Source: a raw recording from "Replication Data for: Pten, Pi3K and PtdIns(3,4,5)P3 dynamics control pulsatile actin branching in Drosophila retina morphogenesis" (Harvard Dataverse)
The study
The authors film living Drosophila retinas (pupal, inferred; exact age not recorded) by confocal microscopy, mostly for about an hour. Wild-type eyes are compared with pten3, Pi3K21B and Rac1 Rac2 mutant eyes, Rac1 overexpression and Pi3K-CAAX clones, using reporters of junctions, F-actin, myosin II, Abi, PIP3, Rac1, Pi3K and Pten. Pi3K makes the membrane lipid PIP3; Pten removes it.

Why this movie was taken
It is one of several recordings of the PIP3 sensor in eyes mutant for Rac1 and Rac2 (EGUF method), for comparison with other genotypes. Grey is tGPH, a GFP-tagged PH domain that reports PIP3. The view is face-on: each ommatidium has four cone cells inside two primary pigment cells, surrounded by lattice cells and bristles. There are 60 frames about 60 s apart, 0 to 59.0 min; 0.106 µm per pixel. No stimulus is recorded. Stacks were z-aligned, Gaussian-smoothed and projected; shown is the pixelwise maximum of two projections, apparently from different depths, at one fixed contrast (gamma 0.8). Depth is therefore lost. The eye is curved and the slab thin, so dark edges, changing visible area or fading may reflect focus drift or bleaching; sudden whole-field jumps are probably stage, focus or animal movement. Brightness is not comparable between movies.

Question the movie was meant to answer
In an eye mutant for Rac1 and Rac2, where is the PIP3 sensor signal, and how, if at all, do its level and distribution change over about an hour?

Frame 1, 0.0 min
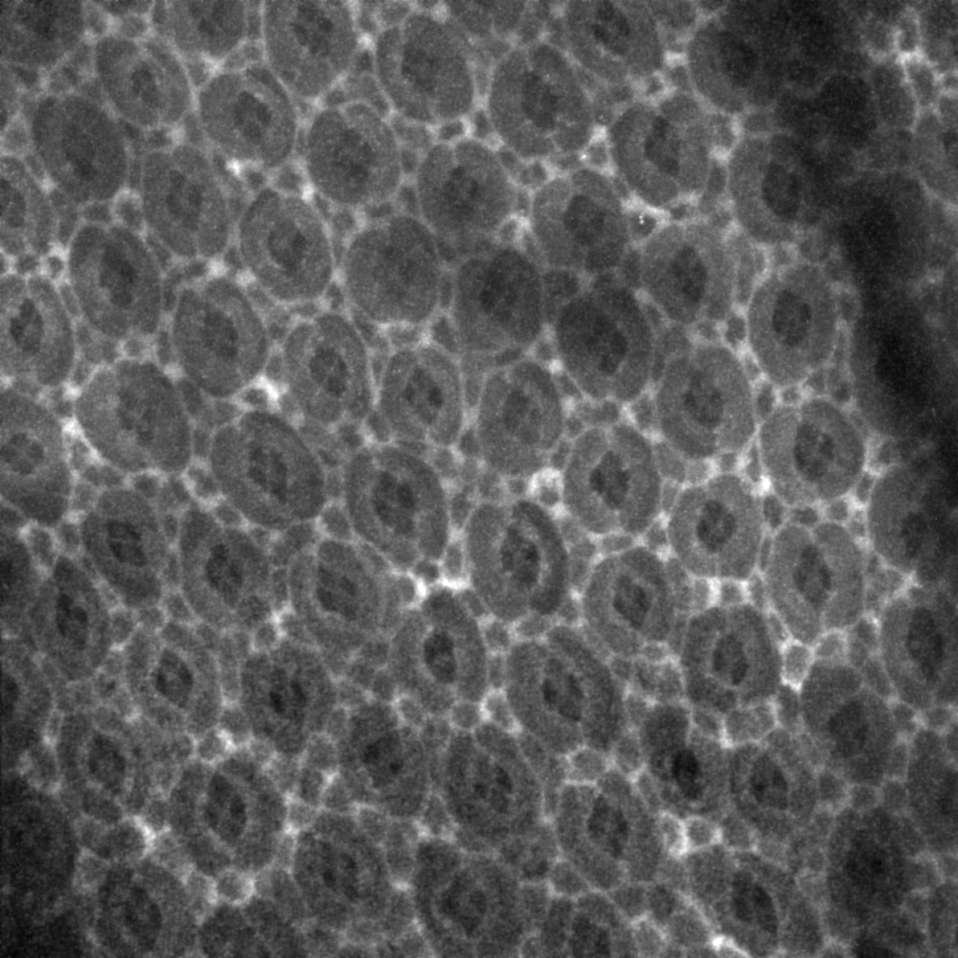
This is the surface of a developing fly eye, where lattice cells share contacts with one another and with the primary pigment cells, and remodel them using actin. In other work, Pi3K makes PIP3 at the plasma membrane, PIP3 helps recruit or activate Rac regulators and the SCAR/WAVE complex that drives branched actin, and Pten clears the lipid. Whether Rac feeds back on Pi3K is less settled: in neutrophil-like cells, overexpressed active Rac raised PIP3, but acutely activating endogenous Rac did not (PMC2518103). Removing Rac1 and Rac2 asks whether PIP3 still accumulates and fluctuates without that partner. The tGPH sensor binds PIP3, but its unbound pool stays in the cytoplasm, so only enrichment at cell edges suggests lipid.

At the start, the sensor is most concentrated in the lattice, along cell borders and in irregular bright patches where several small cells or bristle groups meet. Primary pigment cells carry an even, mostly cytoplasmic haze with modest rims, and the cone cells at each centre are darkest. PIP3 is therefore probably still present at lattice membranes, unevenly from place to place, although overlapping membranes in the projection could exaggerate the patches. The lattice is also irregular, with clusters of small cells and uneven spacing between ommatidia, suggesting imperfect patterning. The dark band is probably tissue outside the slab. One frame cannot show dynamics.

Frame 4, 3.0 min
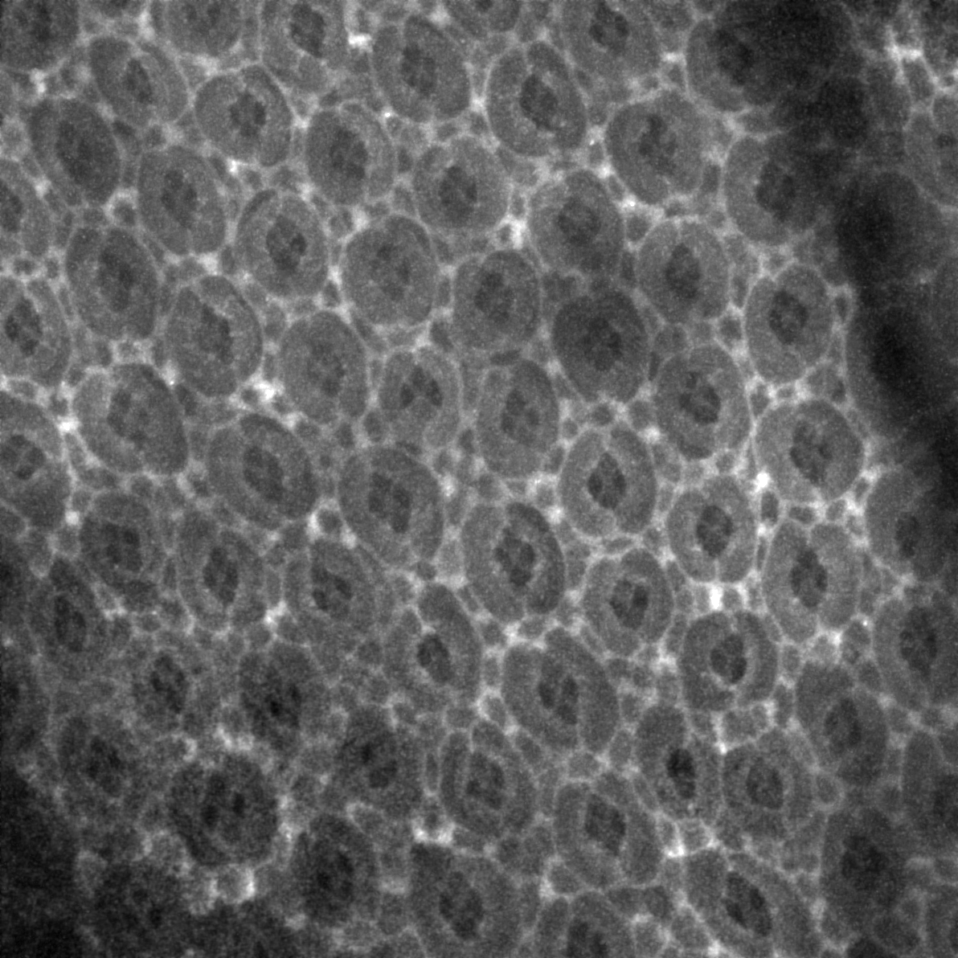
PIP3 at lattice contacts appears to turn over within minutes even without Rac1 and Rac2, with neighbouring sites out of step. A strong tGPH patch where lattice cells meet in the middle of the field fades steadily over three minutes, and the brightly outlined small cell beside an ommatidium to its right also dims. Nearby, a pair of short contacts flanking one small lattice cell between two ommatidia brightens within the first minute; one stays bright while its partner is already weakening by 3 min. A smaller junction toward the lower left roughly holds its signal. Opposite changes among well-focused neighbours are hard to explain by bleaching or whole-field drift, so local shifts in the balance of Pi3K and Pten are probable, although membranes bunching or moving in depth could contribute.

Lattice, primary pigment and cone cells all brighten together by roughly 10%, which points to tissue settling into the imaged slab and not to PIP3 rising in one cell type. The darkening, grainier lower-left ommatidia probably reflect the curved eye leaving the slab, not PIP3 loss. One genotype alone cannot show whether these fluctuations are weaker than normal.

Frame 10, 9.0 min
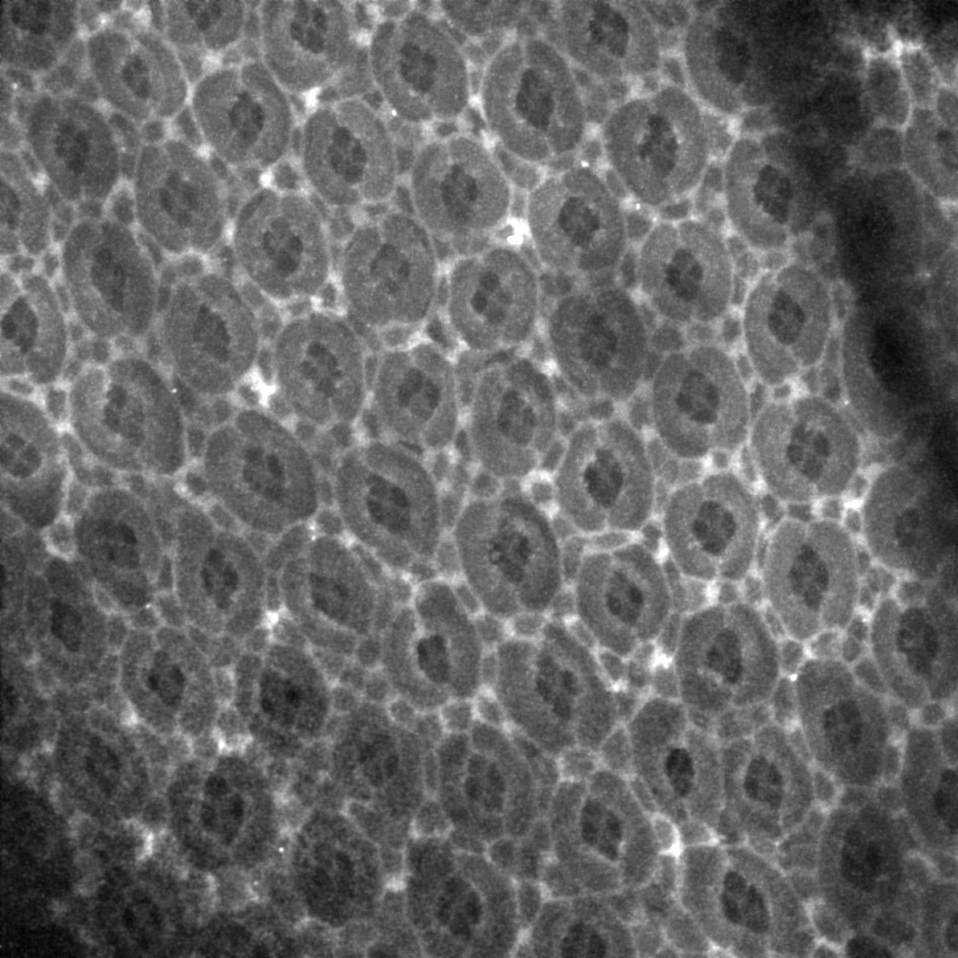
PIP3-rich sites in the lattice keep appearing and dissolving over a few minutes, so without Rac1 and Rac2 the lipid still seems to rise in local, transient episodes. Of the two contacts flanking the small cell on the right, one has lost most of its enrichment by 4 min, while its partner stays distinct from its surroundings through 9 min. A junction nearby, where several lattice cells meet, remains strong throughout. Toward the lower left, one junction peaks around 7 to 8 min before weakening slightly, while a pair of bright lattice patches farther down fades. These unsynchronised rises and falls favour local Pi3K and Pten activity, although membrane crowding remains possible.

A patch beside a small cell in the upper middle becomes conspicuous from about 4 min and persists. The ommatidium next to it brightens as a whole over the same minutes, and the patch was already about twice as bright as its surroundings at the start, so much of this gain is probably tissue coming into the slab. Neighbouring ommatidia that began dark recover in the same way. One lattice cell squeezed between two ommatidia now has a wider profile, so the lattice probably still changes shape somewhat.

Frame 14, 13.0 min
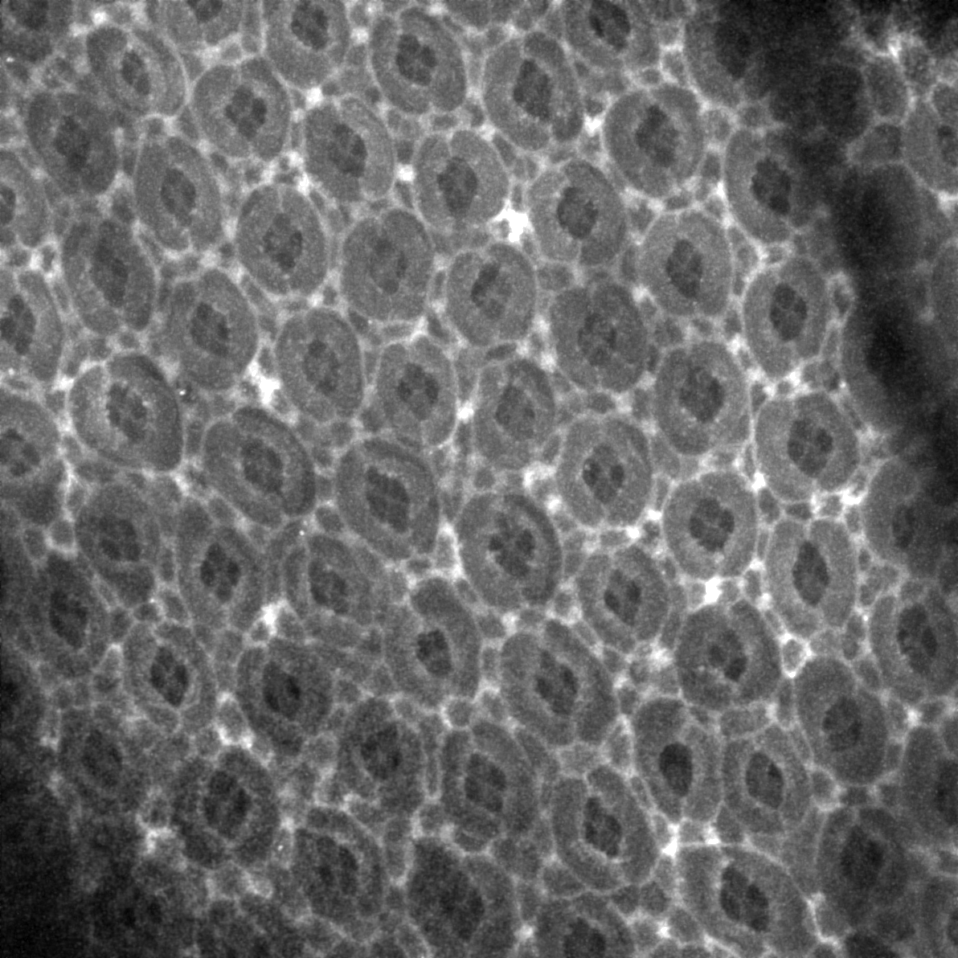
PIP3-rich sites in the lattice are still being exchanged without Rac1 and Rac2, but their lifetimes differ. The patch beside a small cell in the upper middle stays intense and spreads by about half, so at least one site holds its signal for many minutes. Two cells away, a bright lattice contact below an ommatidium peaks around 10 min and has largely faded by 12 min. On the right, the contact beside a small cell that had kept moderate signal becomes intense again from about 11 min, so the same site can be re-enriched within ten minutes. The ring of sensor around a small cell lower down weakens after 11 min, while a junction to its lower right gains signal. Gains and losses side by side again suggest local Pi3K and Pten balance, though membrane overlap could add to it.

The squeezed lattice cell that had widened is now narrow again, so its apical shape probably fluctuates, unless depth changed. Primary pigment and cone cells keep a diffuse signal, and brighten slightly along with the lattice as before; the tissue only drifts slowly by a fraction of a micrometre, so this shared rise is probably optical.

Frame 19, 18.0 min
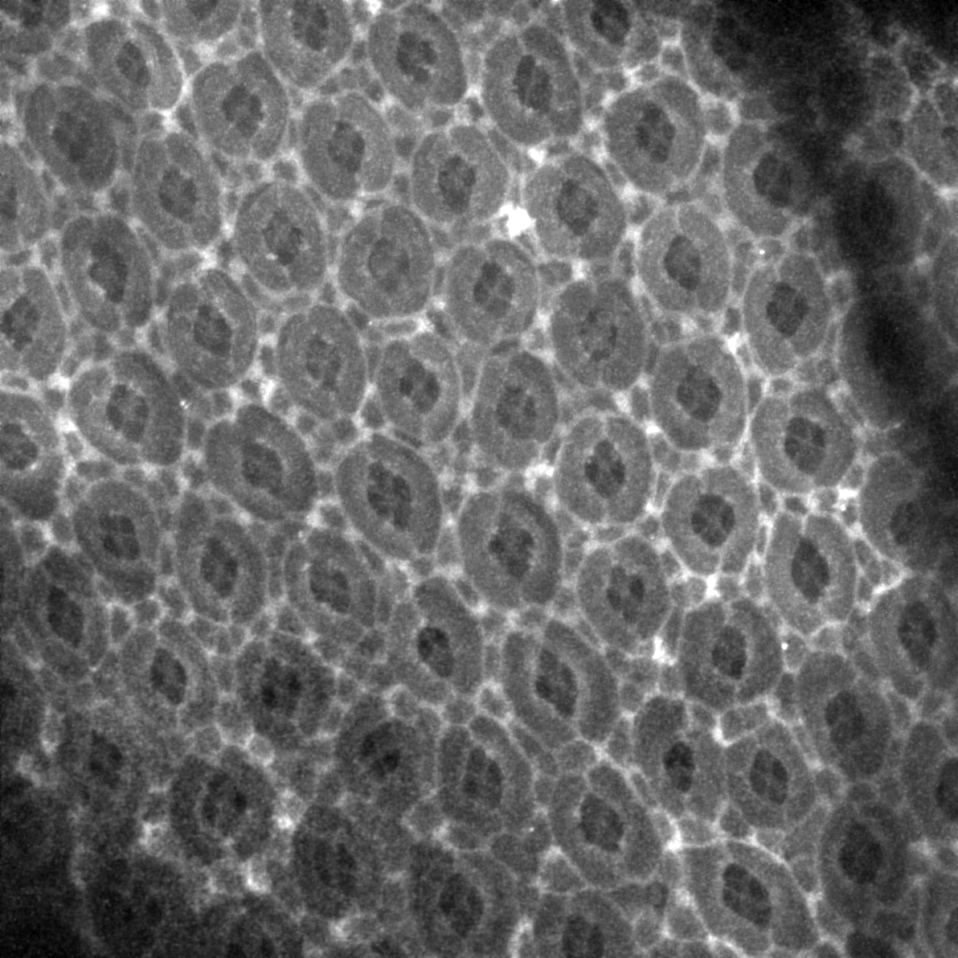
Without Rac1 and Rac2, individual PIP3 sites in the lattice still switch off at different times, while about as many others gain signal. A lattice junction between two central ommatidia loses most of its tGPH enrichment by 14 min, and patches farther left and lower left fade over the next one to two minutes. The contact below an ommatidium in the right half instead stays strong through 17 min, then shrinks by 18 min, while a lattice contact about one cell-length away sharpens. Such staggered endings suggest local lipid clearance, probably by Pten or reduced Pi3K activity, with little sign of tissue-wide coordination.

The upper-middle patch is at its largest, about 8 µm² around 15 to 17 min, and spreads partly around its small cell. This site therefore behaves differently: it could hold sustained PIP3, or simply be tightly packed membrane, perhaps in a bristle group. Its growth argues against bleaching alone. Primary pigment and cone cells keep their diffuse signal, and the ommatidial arrangement is unchanged.

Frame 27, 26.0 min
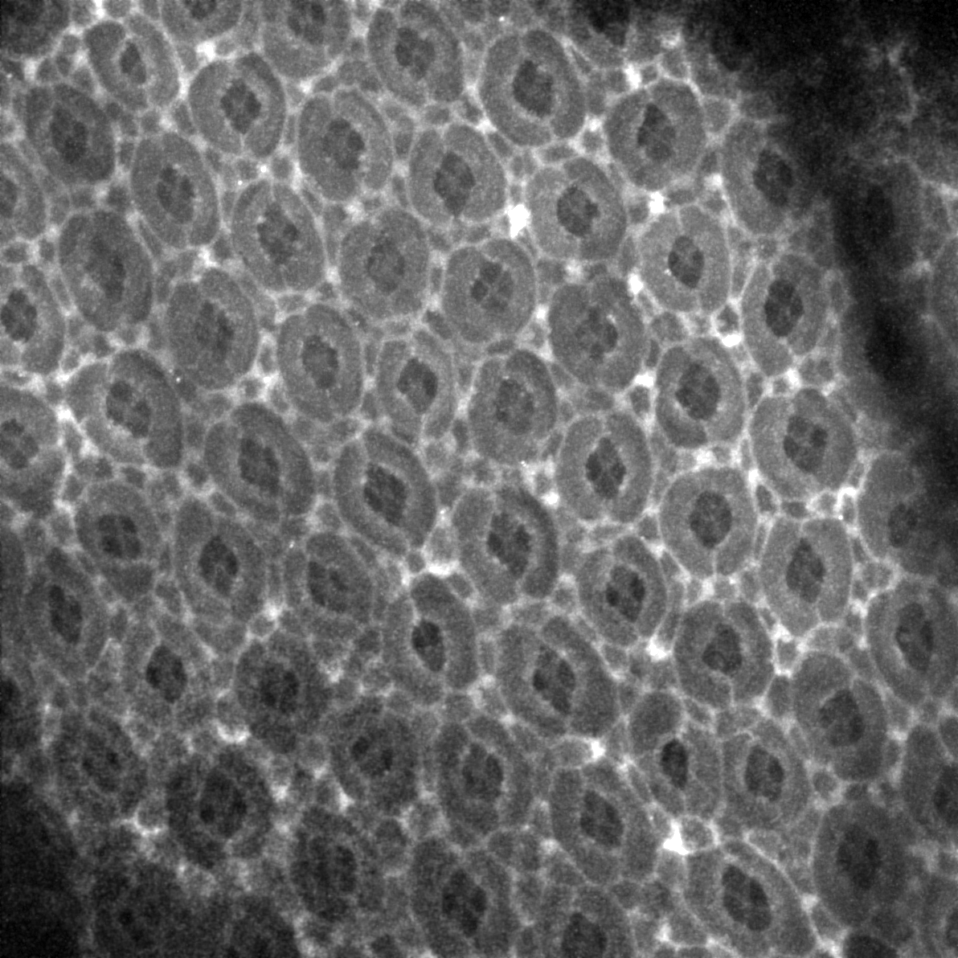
Without Rac1 and Rac2, lattice cells can still raise PIP3 locally within a few minutes, with gains and losses running side by side. At a junction between ommatidia in the lower middle, tGPH rises from 19 min, peaks around 22 min at well over twice the local background, then contracts to a smaller but still strong spot by 26 min. Around the peak, signal extends along the rim of the rounded lattice cell on one side, and at 22 to 23 min a thin process about 1.5 µm long reaches over the triangular cell on the other side before disappearing. This may be a short protrusion or membrane fold carrying PIP3. The two cells remain open throughout, with no widening that clearly follows the signal.

Farther down and to the right, a small cell becomes more open beside a bright junction, and that signal remains strong. Meanwhile, the right-hand contact two ommatidia up loses its enrichment by about 22 min, and a junction to the left brightens near 26 min. These differing schedules support locally controlled lipid turnover. The upper-middle patch persists but is smaller than before, while primary pigment and cone cells remain diffuse.

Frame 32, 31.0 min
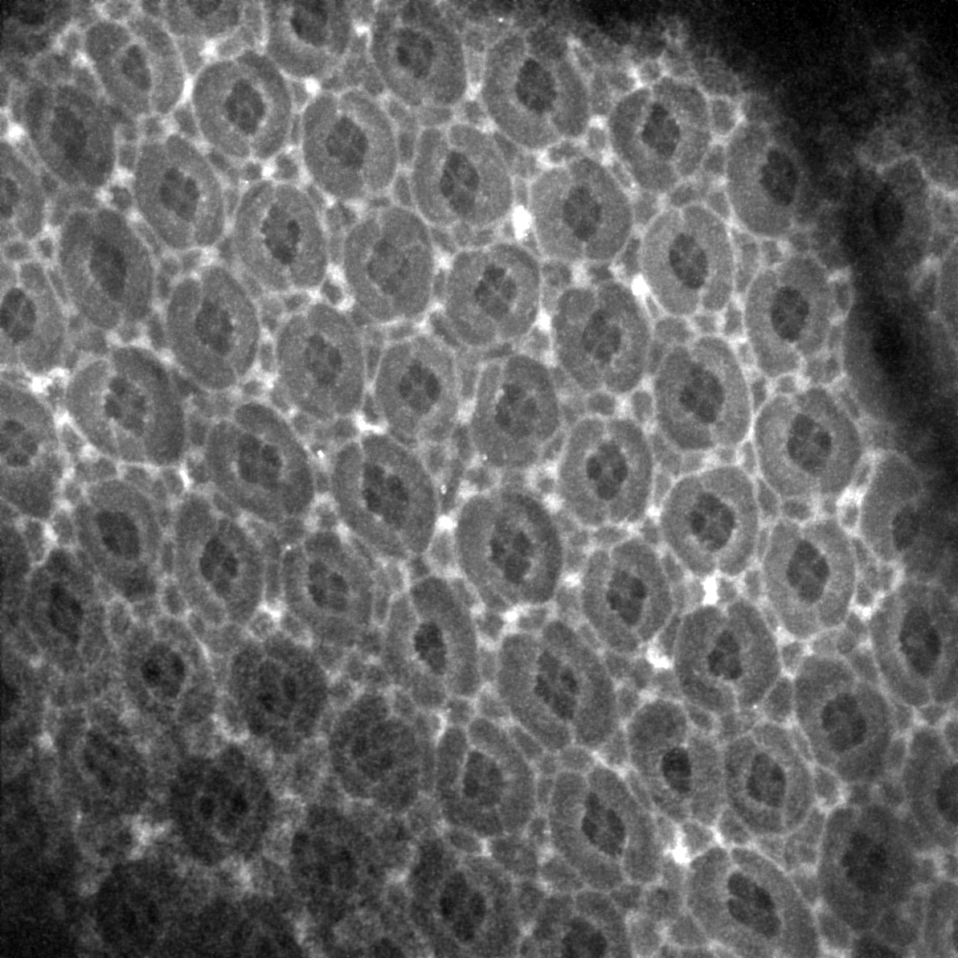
Without Rac1 and Rac2, a PIP3 episode at a lattice junction can still end abruptly. In the lower middle, the small tGPH spot between a rounded and a triangular lattice cell drops within one minute, from 26 to 27 min, and is near background by 29 min. The triangular cell stays open as the lipid signal goes; the rounded cell looks about a fifth smaller by 29 to 31 min, but it had already been shrinking slowly while the signal was high, and its outline is faint. Loss of PIP3 at this site is therefore not followed by collapse of either neighbour. A one-minute loss probably reflects Pten activity or a drop in Pi3K, unless a packed membrane fold came apart.

Other sites switch on meanwhile. The right-hand contact between two ommatidia becomes intense again by 29 min and holds, one nearer the centre strengthens at about the same time, and another to the upper left rises by 30 min. The upper-middle patch persists, so PIP3 turnover remains local, without general decline. Deepening darkness across the lower-left ommatidia is more likely focus drift than lipid loss.

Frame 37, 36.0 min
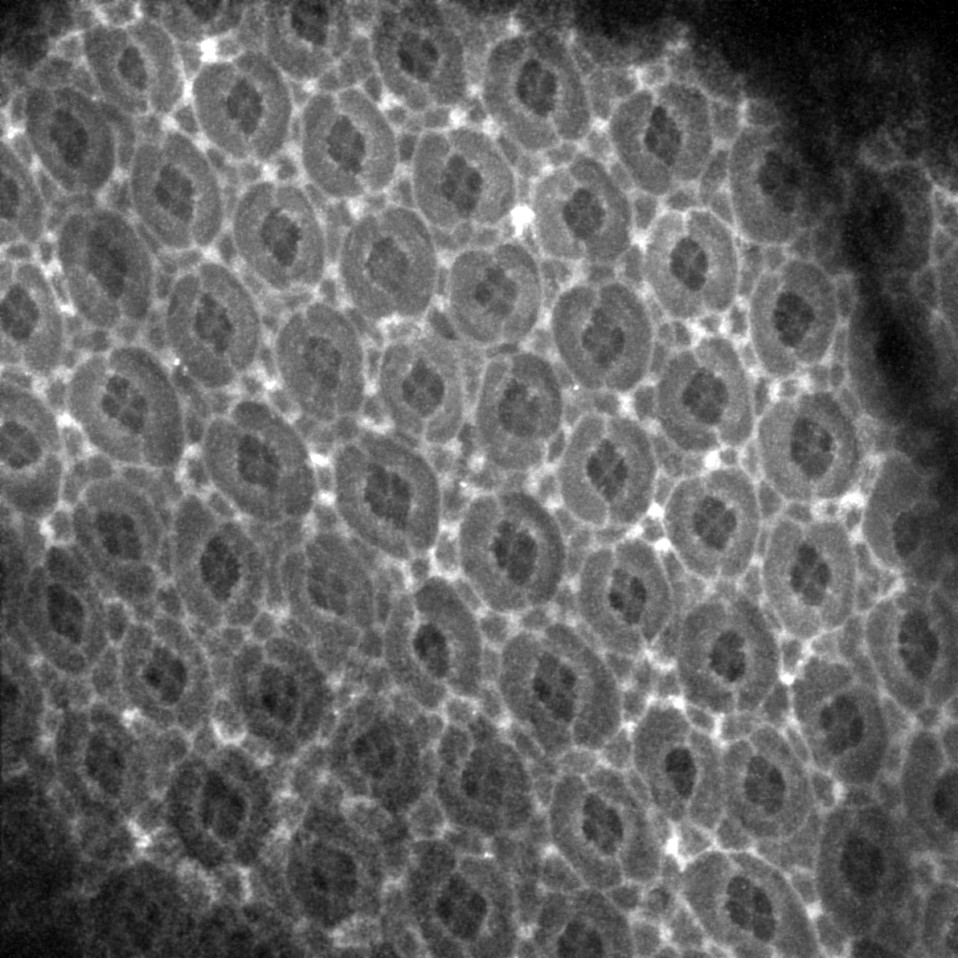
Without Rac1 and Rac2, PIP3-rich lattice sites still turn over within minutes, with separate sites ending and starting in the same interval. The intense contact between two ommatidia on the right is still strong at 32 min, shrinks over the next two minutes and is nearly gone by 36 min. A smaller bright spot beside an ommatidium in the upper right half also fades after 32 min. Meanwhile, an upper-left junction becomes intense by 35 min, and two junctions flanking ommatidia on the right are stronger by 36 min. This exchange again favours local shifts between Pi3K and Pten over a general decline.

In the lower left, tGPH forms a clear crescent around a small cell from about 33 min. This junction was already brighter than its surroundings several minutes earlier, and neighbouring ommatidia become clearer at the same time, so tissue returning to the slab has probably revealed it. That recovery supports the earlier focus-drift reading. The upper-middle patch looks weaker and grainier for a single frame at 33 min, then recovers, so its persistence still stands.

